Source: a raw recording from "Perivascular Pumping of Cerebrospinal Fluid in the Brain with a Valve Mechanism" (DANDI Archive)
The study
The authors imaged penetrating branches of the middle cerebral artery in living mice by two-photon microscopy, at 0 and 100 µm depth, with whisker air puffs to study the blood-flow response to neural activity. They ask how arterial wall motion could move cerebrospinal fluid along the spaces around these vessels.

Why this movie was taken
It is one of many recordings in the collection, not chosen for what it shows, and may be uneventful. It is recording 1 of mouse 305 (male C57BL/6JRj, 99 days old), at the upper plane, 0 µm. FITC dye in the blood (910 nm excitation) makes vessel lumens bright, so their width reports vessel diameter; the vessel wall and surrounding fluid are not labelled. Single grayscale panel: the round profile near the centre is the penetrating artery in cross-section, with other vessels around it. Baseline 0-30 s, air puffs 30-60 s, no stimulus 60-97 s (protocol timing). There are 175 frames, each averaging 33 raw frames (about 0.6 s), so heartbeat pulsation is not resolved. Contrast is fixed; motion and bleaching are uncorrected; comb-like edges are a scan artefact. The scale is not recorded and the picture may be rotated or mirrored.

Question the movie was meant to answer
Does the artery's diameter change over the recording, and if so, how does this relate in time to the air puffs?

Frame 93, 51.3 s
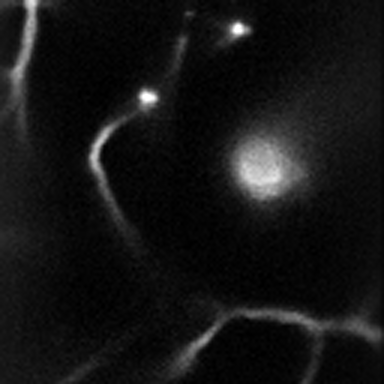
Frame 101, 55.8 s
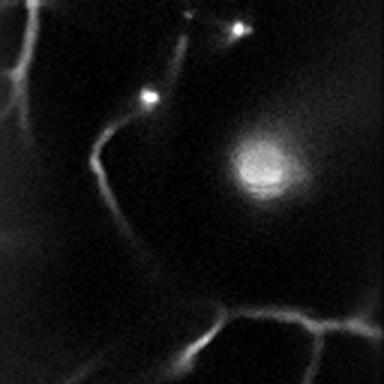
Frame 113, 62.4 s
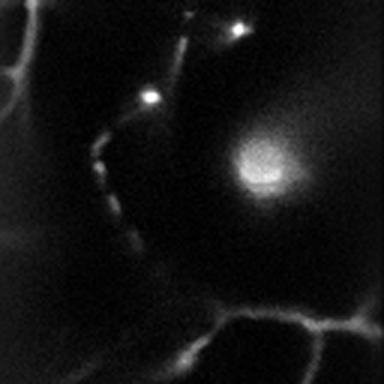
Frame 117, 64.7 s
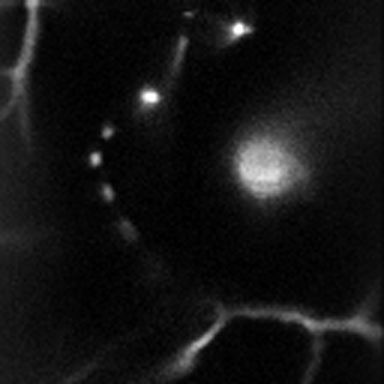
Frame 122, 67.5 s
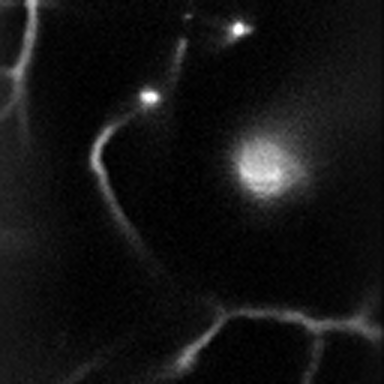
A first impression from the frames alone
Separate flow interruptions share the same dark stretch and nearly the same blunt plasma edge. Seen: at 49.6, 66.3 and 71.9 s the plasma column ends bluntly at almost the same place just past the bend, and the stretch from there to the bright spot is dark. Shorter interruptions at 60.2 and 76.4 s, described in the notes, darken the same stretch. The notes treat these as independent passing trains. Inference: a recurring position points to a fixed feature, such as a narrowing, a pericyte-bearing junction or a site where a white cell lodges, with red cells packing at the end that flow heads toward. Caveat: this stretch is always dimmer, probably because it leaves focus, so edges there could look more alike than they are. The stall at 85 s broke below the bend instead, so the site is not used every time.

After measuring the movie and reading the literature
Repeated capillary stalls, but no proven fixed blockage
One small brain vessel stops and restarts many times, and in three cases its blood column breaks off at almost the same place, but that place is where the vessel goes out of focus, only 6 of 11 clear stops darken the stretch beyond it, and a fixed blockage is not shown.

The claim that needs most support, a fixed feature where the column breaks, was not established. A z-stack, a pericyte label, a white-cell label and raw-rate frames would be needed and were not available. My edge-clustering test came out negative, but it misses a site used by 5 or 6 of 20 edges.

What is seen: one curved capillary repeatedly stops. Plasma carries the dye, so moving blood averaged over 0.6 s looks smooth, while stopped blood shows sharp bright gaps and dark bands. I counted 11 sharp-edged episodes. The first reader noted three moments when the bright column ends just past the bend with the stretch toward the bright spot dark. That is real and far above noise, and the three edges agree at 44-46 px even after dividing by the local average.

Several measurements weaken the reading. The near-spot stretch is below half brightness in 6 of 11 sharp episodes, not in the other 5. Normalised first edges range from 37 to 66 px, and their spread is no tighter near the spot than elsewhere along the vessel. The vessel leaves focus here: simulated ends between 30 and 48 px all look as if they lie at 44-48 px, though ends beyond 48 px are not displaced. The 66.3 s example ends a longer stall in which the frozen pattern drifts, its edge passing from about 61 to 44 px. Averaging cannot easily create edges that last several frames, but it does hide brief stops.

One measurement favours the first reader: the stretch is dark in 10 of 17 dark episodes where 4.8 are expected, p=0.044 after correcting for position. The surplus vanished in frames chosen without that stretch. No narrowing was resolved, but the lumen is under 3 recorded pixels wide.

In the one other movie showing this capillary it stalls three times, the last for about 46 s. The bright edge is then mostly at 96-106 px; the supposed site is too dim to test. Three other capillaries showed no interruptions.

The best account is repeated stalling of one capillary with bands frozen where they happen to be. Low driving pressure, flow reversal and red-cell content are inferred. Repeated short stalls in a subset of cortical capillaries are published (PMC10495839; also); what would be new, a preferred end of this one vessel, is unproven. The source paper could not be opened.

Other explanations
(a) Fixed site near the spot (narrowing, junction or mural cell) favouring stops: about 17%. For: 10 of 17 dark episodes, and three normalised edges at s=44-46. Against: 5 of 11 sharp episodes do not darken it below half, the edge drifts through it in frames 114-119, no resolved width change. Not tested: z-stack, pericyte label.
(b) A white cell lodging there repeatedly: about 10%. For: frames 89-91, with the visible column beyond plasma-bright at 1.2-1.5 times normal. Against: dark bands of similar length elsewhere in frames 113-119. Not tested: white-cell label.
(c) Passing trains with no stall: about 3%. Against: sharp edges survive 0.6 s averaging and stay for several frames (89-91, 117-119, 154-156).
(d) Focus shift or bleaching making the bands: about 2%. Against: spot and artery brightness steady during stalls (SD 2.8% and 1.5%). The near-spot stretch did dim slowly relative to the bend, 0.21 to 0.14-0.16, so some focus drift is real; it was handled with a running median.
(e) Packing at the downstream end: not testable. Main-movie cross-correlations were 0.1-0.28 and two windows failed.

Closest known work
Nearest opened: PMC10495839 (passages), Bessel-beam two-photon of cortex in which most stalls last under 8 s and a subset of capillaries repeatedly stalls. Same: short repeated stalls of one capillary seen as stationary red-cell shadows. Differs: whole capillaries scored; no position within a capillary in the passages read. Left as new: only an unproven preference for one end of one capillary.
PMC12340613 (passages): stalls recur in the same capillaries and lower oxygen. Same: recurrence. Differs: oxygen, not position.
PMC8962364 (passages): stalled and re-stalled segments by OCT, more after pericyte loss. Differs: 6.3 s sampling, 10 µm resolution.
PMC6750893 (passages): capillary flow fluctuates with red-cell distribution. Differs: no stall site.
PMC11537984 (abstract only): pericyte constriction and immune-cell stalling in Alzheimer's model mice; relevant to rivals a and b.

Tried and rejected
Occupancy test on my own list of 10 episodes gave p=0.0002; rejected because some were picked for darkness there, and replaced by all 17 dark episodes and blind frames (which includes some noisy frames). Clustering test kept but shown to be weak by planted edges. FWHM found no narrowing but could miss one. Main-movie flow direction inconclusive. Other vessels showed no consistent change in the stall frames tabulated. Link to puffs not tested: sharp stops occur in baseline, puffs and after. Could averaging produce it? 33 raw frames are averaged, so a stop shorter than a frame appears as partial darkness and motion within a frame is lost; this can blur edges and hide brief stops but is unlikely to make sharp edges lasting several frames. Gamma was undone; clipped-to-zero pixels near the stretch were 0.35%. Bicubic enlargement limits edge precision to about 3 displayed px.

